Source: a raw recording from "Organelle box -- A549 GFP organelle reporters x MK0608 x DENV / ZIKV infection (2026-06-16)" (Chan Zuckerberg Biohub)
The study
Live A549 human lung adenocarcinoma cells carry one GFP organelle marker and one mCherry virus reporter. Wells are uninfected or infected with dengue or Zika virus, with MK-0608 (an inhibitor of viral genome replication) or its solvent DMSO.

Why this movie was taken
It is one of 16 fields of well C3, dengue virus plus DMSO, the infected arm without drug; fields of one well may overlap. Top left: GFP-G3BP1, a stress granule marker. Top right: label-free phase, one plane. Bottom left: mCherry pAL40, a dengue infection sensor; from general knowledge, such sensors are anchored in the endoplasmic reticulum and move into the nucleus once the viral protease cuts them. Bottom right: merge, GFP green, mCherry magenta. Spinning-disk confocal, 0.353 µm per pixel. Four frames, at 0, 6, 12 and 18 h after the first; filming began a few hours after virus was added, dose not given. Cells can move, divide or detach unseen between frames. GFP is a maximum projection that may miss part of the cells' depth. Gamma is 0.7, bright parts can saturate, and bleaching, drift and focus are uncorrected.

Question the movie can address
Do the distributions of G3BP1 and of the dengue sensor, and the cells themselves, change over 18 h, and if so in which cells and when?

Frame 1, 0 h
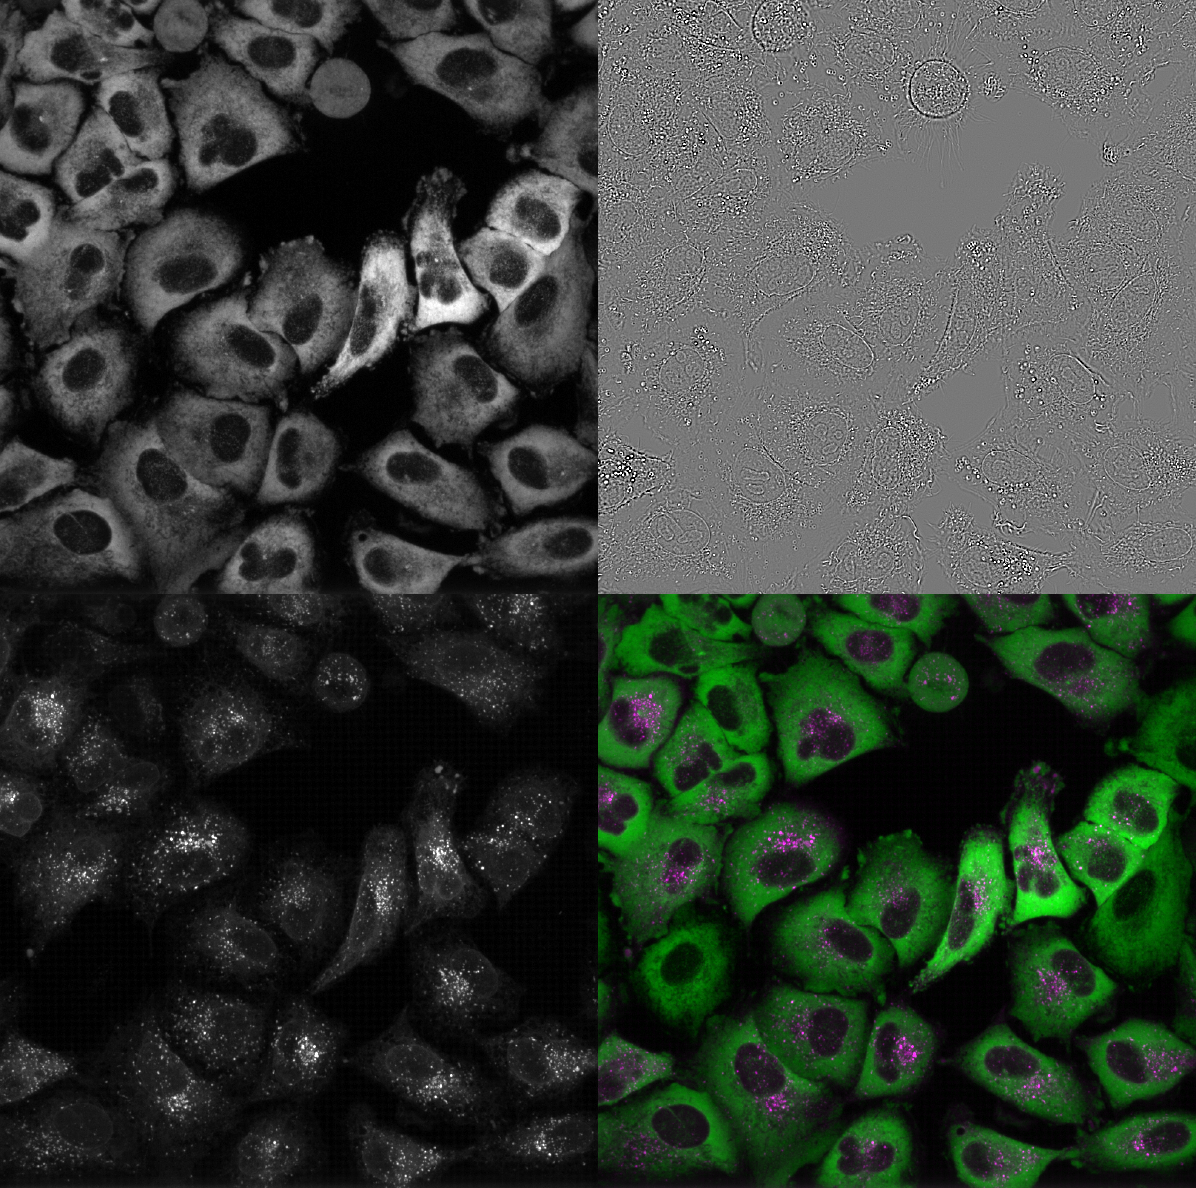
These lung carcinoma cells report two sides of an encounter with dengue virus. G3BP1 is an RNA-binding protein that is normally spread through the cytoplasm; when translation initiation stalls, it condenses with untranslated mRNA into stress granules. Dengue replicates on ER membranes, where its NS2B-NS3 protease matures the viral polyprotein. That protease should also cut the ER-anchored sensor, freeing mCherry to enter the nucleus. With only DMSO present, replication is not blocked, so the film asks which cells cross that threshold, and whether G3BP1 condenses when they do.

For now, most cells look unstressed. G3BP1 fills their cytoplasm almost evenly and is kept out of the nuclei, with only rare small specks, which are not convincing stress granules. Its level varies, highest in two narrow cells beside the gap. The sensor sits mainly in puncta clustered beside the nuclei, probably mCherry accumulating in lysosomes or related compartments, over a weaker cytoplasmic haze that rims many nuclei, as an ER-anchored protein should. At least two well-spread cells have almost none and could not report infection. No nucleus is strongly filled, and a faint haze over some is not evidence of cleavage. Two round cells have G3BP1 throughout apart from a faint central band, probably the chromosomes, and one has radiating retraction fibres, so both are probably in mitosis. Several nuclei are lobed, already so at this first time point.

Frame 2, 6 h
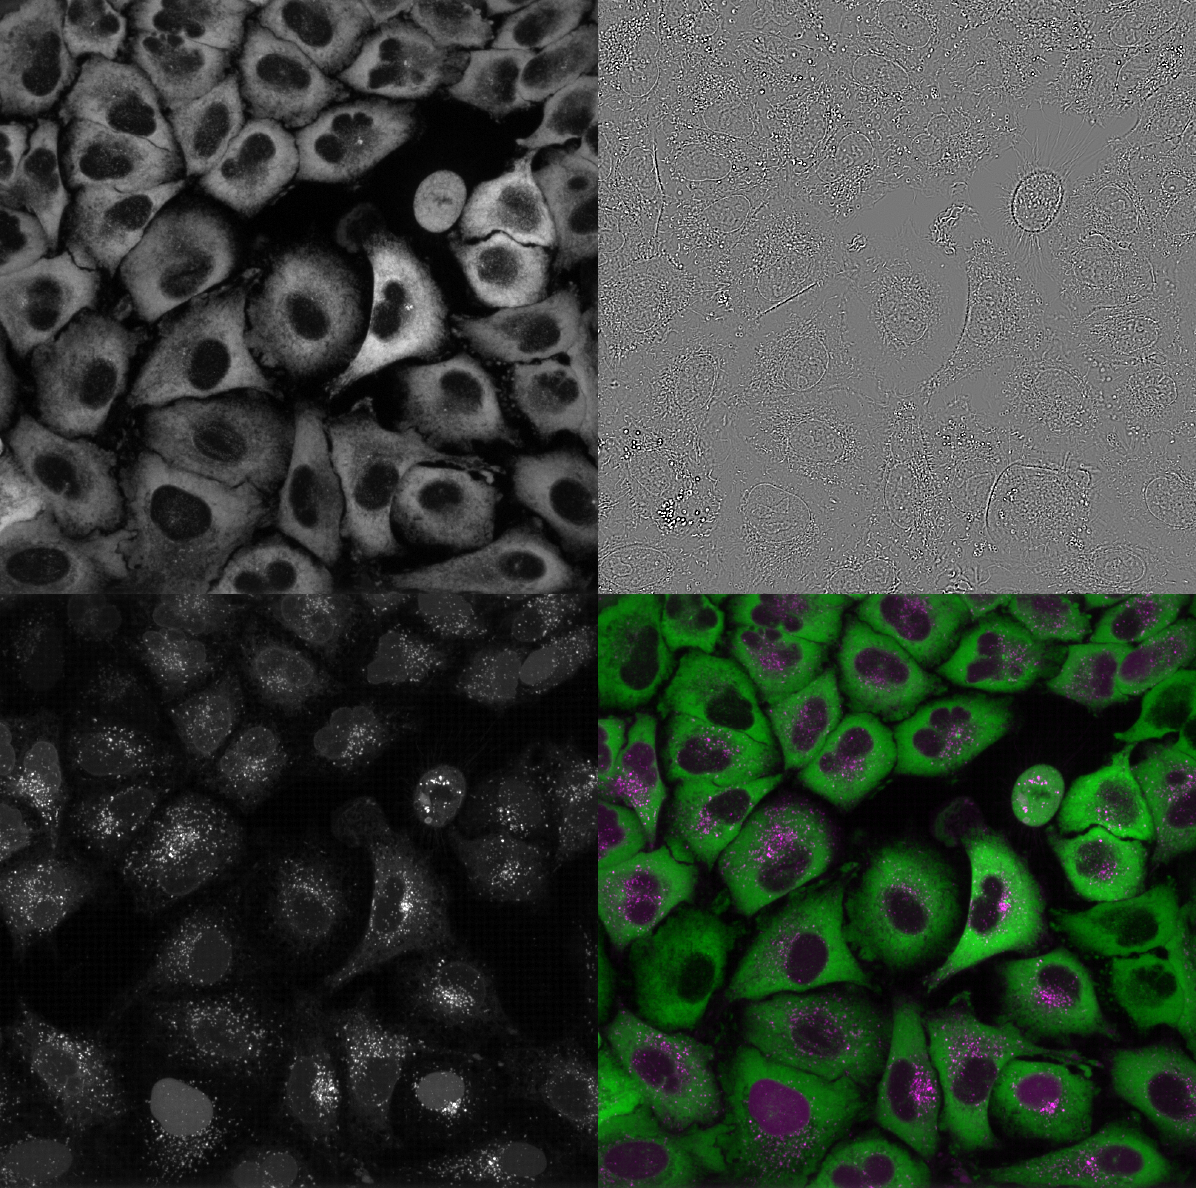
Dengue protease has probably become active in a minority of cells. Near the lower edge, mCherry now fills two nuclei evenly, one in a large spread cell and one in a smaller, compact cell. The large cell is probably the one that sat there at 0 h with a dark nucleus. Several other nuclei carry a weaker, less certain signal; some cells in the uninfected wells show a similar faint nuclear signal, so these cannot be counted as cleavage. Many remain dark, so infection is asynchronous. Perinuclear puncta persist in both converted cells, while their cytoplasmic haze is low, suggesting that the puncta are not the pool the protease releases.

G3BP1 has not responded: it stays smooth in the cytoplasm of both, so sensor cleavage has not been accompanied by visible stress granules. In other cells, flaviviruses including dengue often suppress granule assembly (PMC6613768), but granules could also have formed and dissolved between frames.

Cells have crept into the gap, and one round cell there, with retraction fibres and a central band low in G3BP1, is probably in mitosis.

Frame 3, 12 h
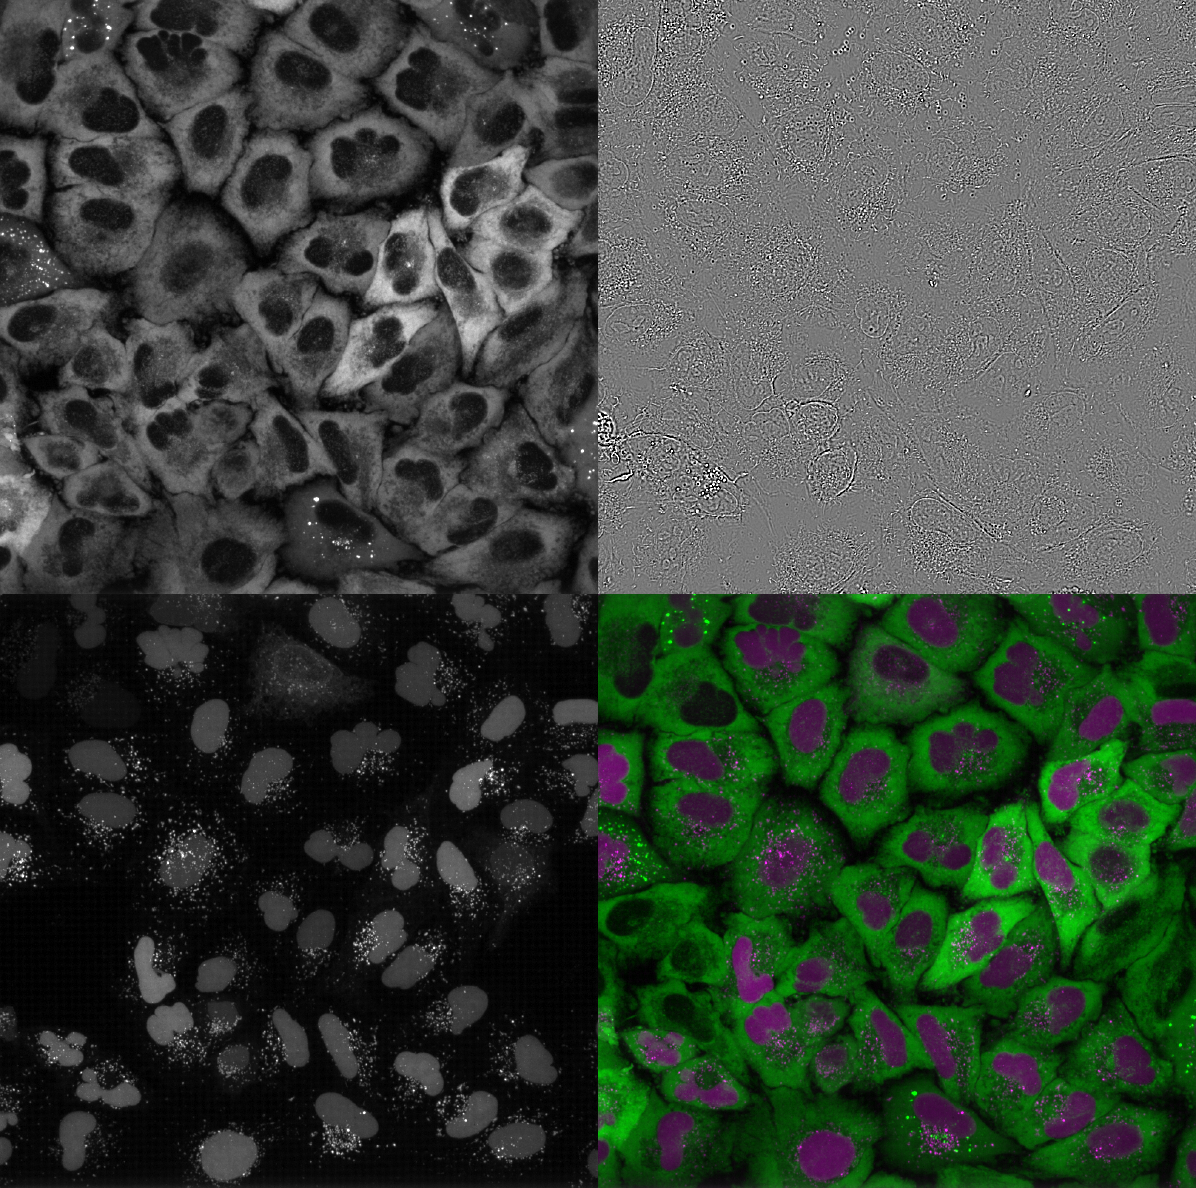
Dengue protease has probably become active across most of this field: between 6 and 12 h, mCherry came to fill most nuclei while its cytoplasmic haze faded several-fold, as expected if cleavage releases an ER-anchored pool. Uninfected cells in the same experiment kept their haze and did not fill their nuclei, so bleaching or crowding does not explain the shift. Perinuclear puncta persist. At least one cell, near the top, remains unconverted: its mCherry keeps an ER-like network and a nuclear rim without filling the nucleus. Others carry too little sensor to judge.

A small minority now also condense G3BP1. Bright granules appear in about five cells: one near the lower edge, one at the left border, two at the top and one at the right border. The first four have mCherry-filled nuclei; the nucleus of the fifth lies at or beyond the edge of the field. Diffuse G3BP1 is dimmer in the clearest of them than in neighbours, consistent with recruitment into stress granules, perhaps because viral double-stranded RNA activates PKR and stalls translation, as in other dengue-infected A549 cells (PMC10653888); neither is measured here. Most converted cells stay smooth, so cleavage alone does not predict granules; viral suppression or brief, missed granules could explain this.

The gap has filled with smaller, crowded cells, probably through both migration and division.

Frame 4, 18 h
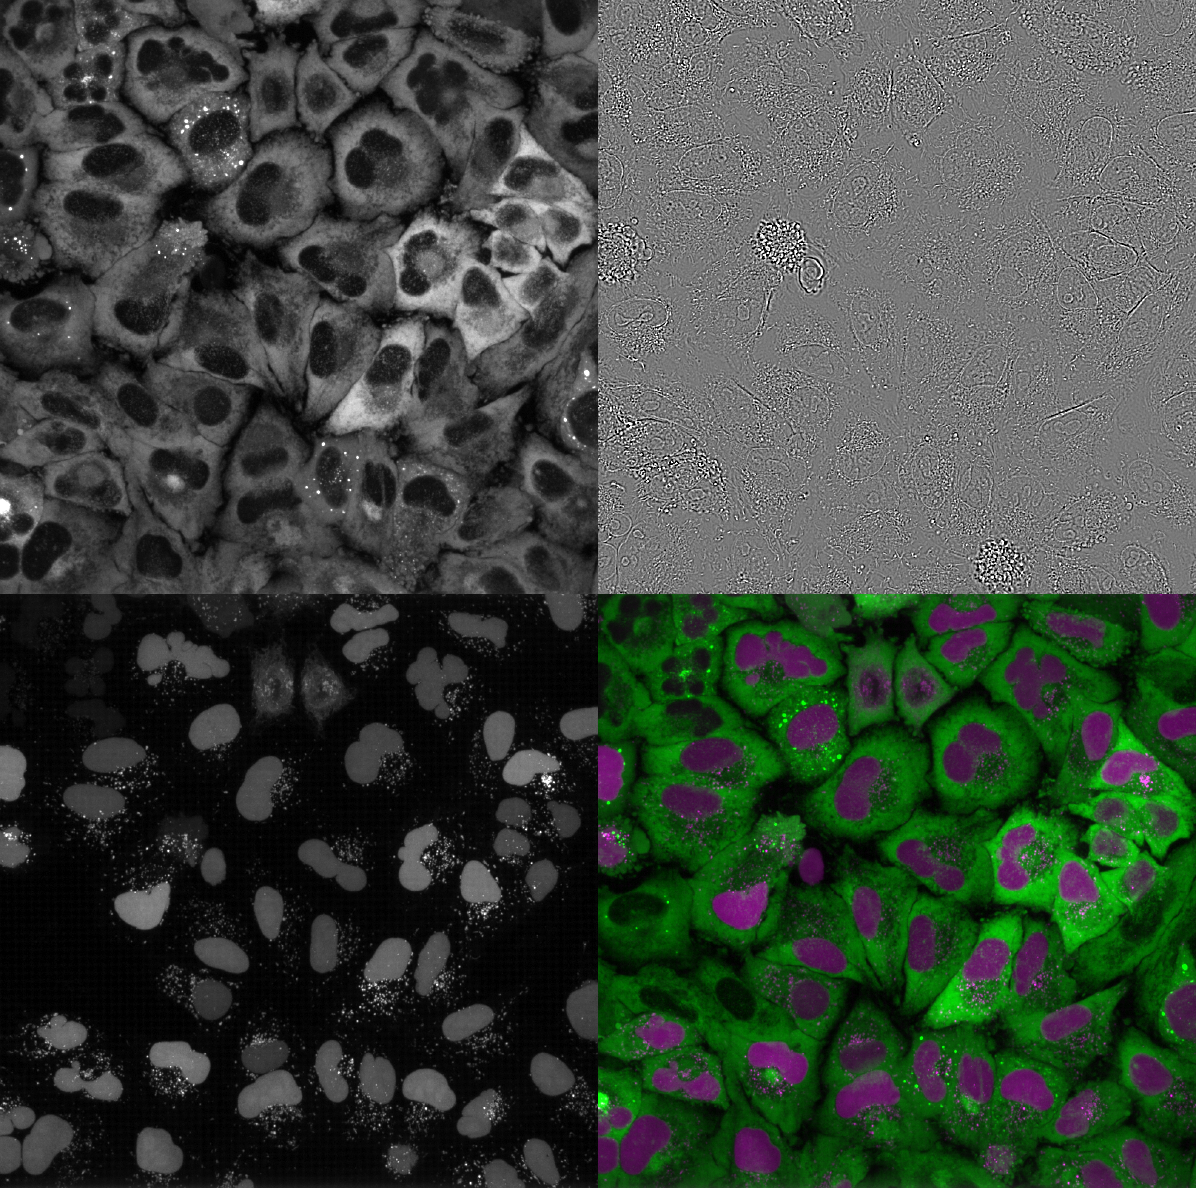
More infected cells now condense G3BP1, and some cells are probably dying. Granule-bearing cells have roughly doubled, to about ten, but remain a minority, though most nuclei are still filled with cleaved sensor. One cell near the top gives the clearest order: a nucleus in the same place was already filled at 12 h while its G3BP1 was smooth, and its cytoplasm is now full of bright granules, so here stress-granule formation probably followed protease activity by hours. A cell by the left border also has granules but too little sensor to report infection.

Three shrunken, knobbly bodies have appeared in phase, suggesting blebbing and death, though the route is not measured. Two contain G3BP1 granules, and the one at the left border lies where a spread granule-bearing cell sat at 12 h. This could link late stress to death, but identities across six hours are uncertain.

Several converted cells also gather G3BP1 into a smooth patch against an indented nucleus, perhaps around viral replication membranes, or simply in thicker cytoplasm.

The unconverted cell near the top is replaced by two matching small cells, both with the sensor still in an ER-like cytoplasmic network: probably its daughters, still without detectable protease activity.

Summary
Dengue makes its proteins on ER membranes, where its protease should cut the ER-anchored sensor and free mCherry to enter the nucleus. G3BP1 stays diffuse in the cytoplasm unless stalled translation drives it into stress granules with mRNA.

At 0 h, most cells kept G3BP1 smooth and had no strongly filled nuclei, with the sensor in perinuclear puncta and a weak cytoplasmic haze. By 6 h, mCherry clearly filled two nuclei near the lower edge and more weakly marked several others. By 12 h, it filled nearly all nuclei of cells with measurable sensor (32 of 34) and the haze had faded, so protease activity probably spread through the field between 6 and 12 h. The puncta persisted, probably as a separate, perhaps lysosomal, pool.

G3BP1 granules appeared in about five cells at 12 h and roughly twice as many at 18 h, always a minority. By 18 h, three shrunken, knobbly bodies suggested that some cells were dying. Meanwhile, cells filled the gap, probably by migration and division.

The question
The movie answers it partly. The sensor's shift is clear: a few nuclei at 6 h, most at 12 and 18 h. G3BP1 also changes, but only in a minority at 12 and 18 h; clear cleavage precedes visible granules in the field as a whole, and in one cell near the top that was converted but smooth at 12 h and granular at 18 h. Most granule-bearing cells have mCherry-filled nuclei, yet most converted cells stay smooth. One granule-bearing cell had too little sensor to judge. Cell crowding is clear by 12 h, and probable death is clearest at 18 h.

Other wells support infection as the cause of the sensor shift. In two uninfected fields, none of 160 measured nuclei filled at 12 or 18 h, though those cells also closed their gaps, so crowding is not a sign of infection. With MK-0608, fewer nuclei filled and later, but many had by 18 h, so the drug delayed rather than abolished cleavage. Clear clusters of granules were lacking in the uninfected fields at 12 and 18 h, but one cell there had a few at 6 h and one drug-treated cell had many at 12 h. Granules are therefore not exclusive to unblocked infection. With one well per condition and few fields, neither granules nor deaths can be firmly attributed to the virus. Six-hour gaps leave identities uncertain and could hide brief granules.

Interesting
1. The cells richest in G3BP1, beside the former gap, show no clear granules at 12 or 18 h despite mCherry-filled nuclei. In other work, excess G3BP1 promotes granules (PMC13036192), and dengue-infected cells form fewer granules under arsenite (PMC5225315), so these cells may lack the trigger or the virus may block assembly. Confidence: moderate. Test: arsenite challenge, with phospho-eIF2α and viral RNA staining.

2. A sensor-rich cell near the top stayed unconverted at 12 h; two matching cells, probably its daughters, remained so at 18 h. They may be uninfected or restrict replication, or carry an uncleavable sensor. Confidence: high for unconverted, moderate for lineage, low for cause. Test: frequent imaging, then dsRNA or NS3 staining.

3. Several converted cells at 18 h gather smooth G3BP1 against indented nuclei. Viral replication membranes may recruit it or press on the nucleus, but thicker cytoplasm could look alike, and lobed nuclei were present at 0 h. Confidence: low. Test: confocal stacks with NS3, dsRNA and a free cytoplasmic marker, including uninfected cells.

